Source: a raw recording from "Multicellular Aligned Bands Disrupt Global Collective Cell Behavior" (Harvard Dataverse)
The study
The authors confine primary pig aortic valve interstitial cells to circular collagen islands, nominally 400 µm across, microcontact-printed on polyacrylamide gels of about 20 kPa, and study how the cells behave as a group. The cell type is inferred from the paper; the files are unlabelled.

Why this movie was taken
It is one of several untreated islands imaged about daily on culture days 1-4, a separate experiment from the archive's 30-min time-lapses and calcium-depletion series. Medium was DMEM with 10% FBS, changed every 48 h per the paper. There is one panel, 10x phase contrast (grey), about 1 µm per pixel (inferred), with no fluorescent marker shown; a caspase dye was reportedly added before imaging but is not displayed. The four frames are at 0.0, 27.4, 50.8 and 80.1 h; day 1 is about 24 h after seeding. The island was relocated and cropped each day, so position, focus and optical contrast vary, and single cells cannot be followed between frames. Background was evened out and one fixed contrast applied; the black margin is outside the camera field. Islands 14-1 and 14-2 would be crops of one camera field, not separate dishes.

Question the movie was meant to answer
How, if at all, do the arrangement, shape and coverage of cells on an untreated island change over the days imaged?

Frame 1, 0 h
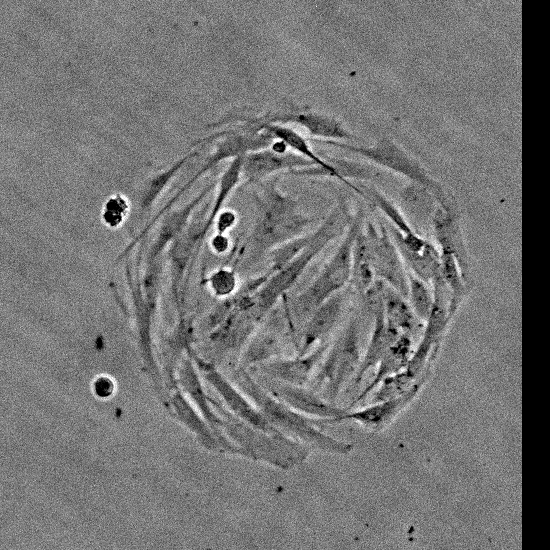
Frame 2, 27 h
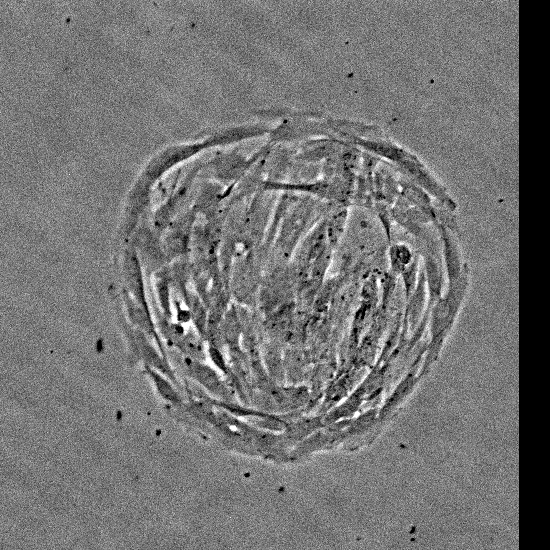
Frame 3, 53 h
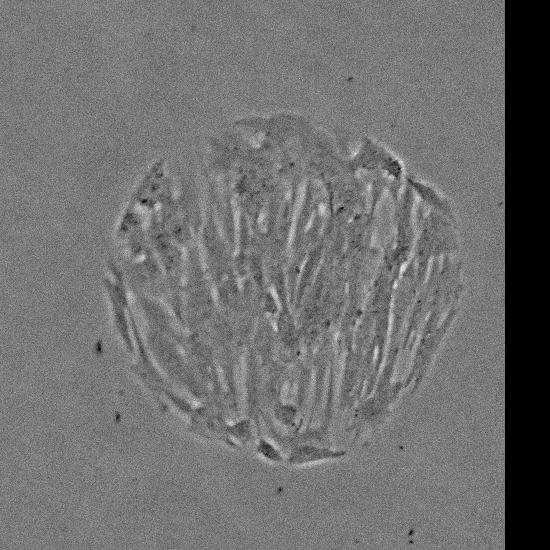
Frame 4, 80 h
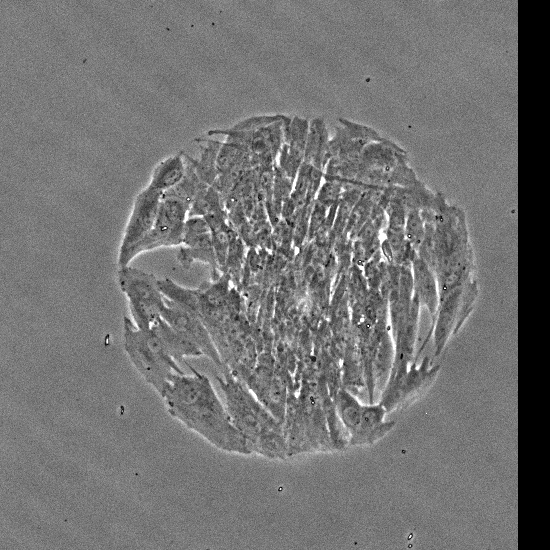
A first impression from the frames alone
Two gap geometries coexist: a large opening across the shared axis and many slits along it. At 80 h the largest hole, about 90 by 40 µm, is elongated radially, roughly perpendicular to the top-to-bottom axis, and has a smooth concave upper edge. The slits in the upper core and the lower-right gaps run along the axis between tapered cells. Known mechanics suggests that axial tension opens a break across its own direction, whereas lengthwise slits mean side-by-side cells are parting. The sheet may therefore be failing in two ways, by end-to-end rupture on the left flank and by loss of lateral contact elsewhere. The notes treat all the holes as one process.

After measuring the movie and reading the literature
One sideways hole among many lengthwise gaps
On day 4 of this island of heart-valve cells, one large hole lies across the island's main cell direction while most gaps run along it, but it is the only clear case in four islands, so two separate kinds of failure are not shown.

The tests the two-mechanism claim needs cannot be run here: time-lapse through opening, junction or tension maps, and the caspase image. What is seen is shape on one day. One clear hole in four islands lies across the main cell axis.

On day 4 the left-flank hole is about 83 x 35 pixels with its long axis at 165 degrees; core cells run at 92-96. An automatic mask gives 166, and redrawn outlines stay within 160-171. The interior is near bare gel. These are single, unaveraged frames, and focus or halo is unlikely to have made the hole.

The angle to nearby cells is less secure. Simple rings give 45-65 degrees, but excluding bright edges spreads it over 0-77, and order around the hole is lower than in like rings elsewhere. Cells above lie nearly across the hole, as end-to-end rupture would predict; those below are only 30-43 degrees off. Cells here bend round the rim.

Most small gaps do follow the cells, less tightly than first measured, because slit edges help set the axis. With edges excluded, 55 of 70 slits lie within 30 degrees, closer than shuffled directions allow. Two of three other islands pass the same test; 28-1 does not. A lower-left gap is intermediate, 23 degrees from local cells and 55 from the core axis, so the gaps do not split cleanly in two.

Among enclosed gaps in all four islands, 2 of 14 exceed 45 degrees from local cells. Openings at the rim exceed it in 7 of 13, but that mask merges outside background. Concave bays near axis ends recur in the three others by eye. In 28-1 an axis-parallel lens-shaped gap on day 3 sits about where a large bay stands on day 4; if they are one opening, the same process can give both shapes. Cells were not followed.

My preferred reading is contraction opening the sheet wherever attachment yields, with shape set by whether neighbours are parallel, bent or released at their ends. It is inferred, and overlaps the reader's end-to-end failure. Death or loss of a cell is also open. Cells may also realign along a growing hole, as a simulation finds, so final neighbours need not record the cause.

Contraction-driven holes are known in smooth-muscle sheets (PMC10008632). What is left as new is a hole-to-cell angle, from one hole. The source paper could not be opened.

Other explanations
1. Two distinct failures (axial end-to-end rupture on the left, lateral parting elsewhere). FOR: 45-65 deg to local cells in the halo-kept rings, 76-90 deg to cells above, bowed edge, day-3 cells across the site. AGAINST: 1 hole in 4 islands; with edges excluded the local angle ranges 0-77 deg; lower-edge cells only 30-43 deg off; an intermediate gap exists; no torn ends shown. About 20%. 2. Loss, death or detachment of one or a few cells, then retraction. FOR: a few cells in size, holds a cell process; rounded cells in the region on days 1-2. AGAINST: no debris at the hole on day 4; caspase image not supplied. About 15%. 3. A lengthwise slit later widened sideways. FOR: 28-1, days 3-4, by eye. AGAINST: no slit resolved at the site in low-contrast frame 3. About 10%. 4. Artefact of halo, focus, crop or background division. AGAINST: single frames, no averaging or projection; hand and automatic outlines agree within 1 deg; interior near bare gel. Halo does bias slit and local-axis numbers. Under 3% for the hole itself. 5. Never covered: AGAINST, site textured on all three earlier days. Under 3%.

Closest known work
PMC10008632 (opened, passages and one long section), the nearest: smooth-muscle sheets open holes by their own contraction, modelled as brittle fracture with a parabolic edge; cells spanning the hole tear off. Same: contractile elongated cells, phase contrast, spontaneous holes. Differs: unconfined multilayers, time-lapse; the passages read do not compare hole axis with cell axis. Left as new: only that comparison, from one hole. PMC13469578 (opened, passages): simulated holes near nematic defects; cells tangential to the edge go with hole growth. Differs: model, no valve cells, no two gap types; its cited MDCK work was not opened. PMC13274700 (abstract only, not opened): detached fibroblast sheets contract most along the cell axis; no spontaneous gaps described. PMC10334361: source paper, unavailable.

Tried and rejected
A check's bare-gap angles are not used: it split the left hole and its convex hull was distorted by debris. Its slit deviations (6-8 deg) share edges with the axis estimate and were inflated; a check reran them without bright edges and they weakened, failing the shuffle in 28-1. That rerun leaves only 23-27% of island pixels, so it may be too harsh. Edge exclusion also made the local axis at the left hole unstable (0-77 deg). The circular mask merges rim background and branched gaps (9-1 gaps 2, 3, 9, 17; 19-2 gap 2) and missed the large 28-1 bay, so 2 of 14 is rough. My first report gave the local axis as 101-106 and 50-65 deg off; a check also holds 121 deg, making it 45-65. It also left out that cells above the hole favour the rival. No test of two angle classes: one clear transverse hole cannot support one. Slit tracing at the site in frame 3 failed for lack of contrast. No caspase channel; time-lapse and calcium-depletion movies were not offered.

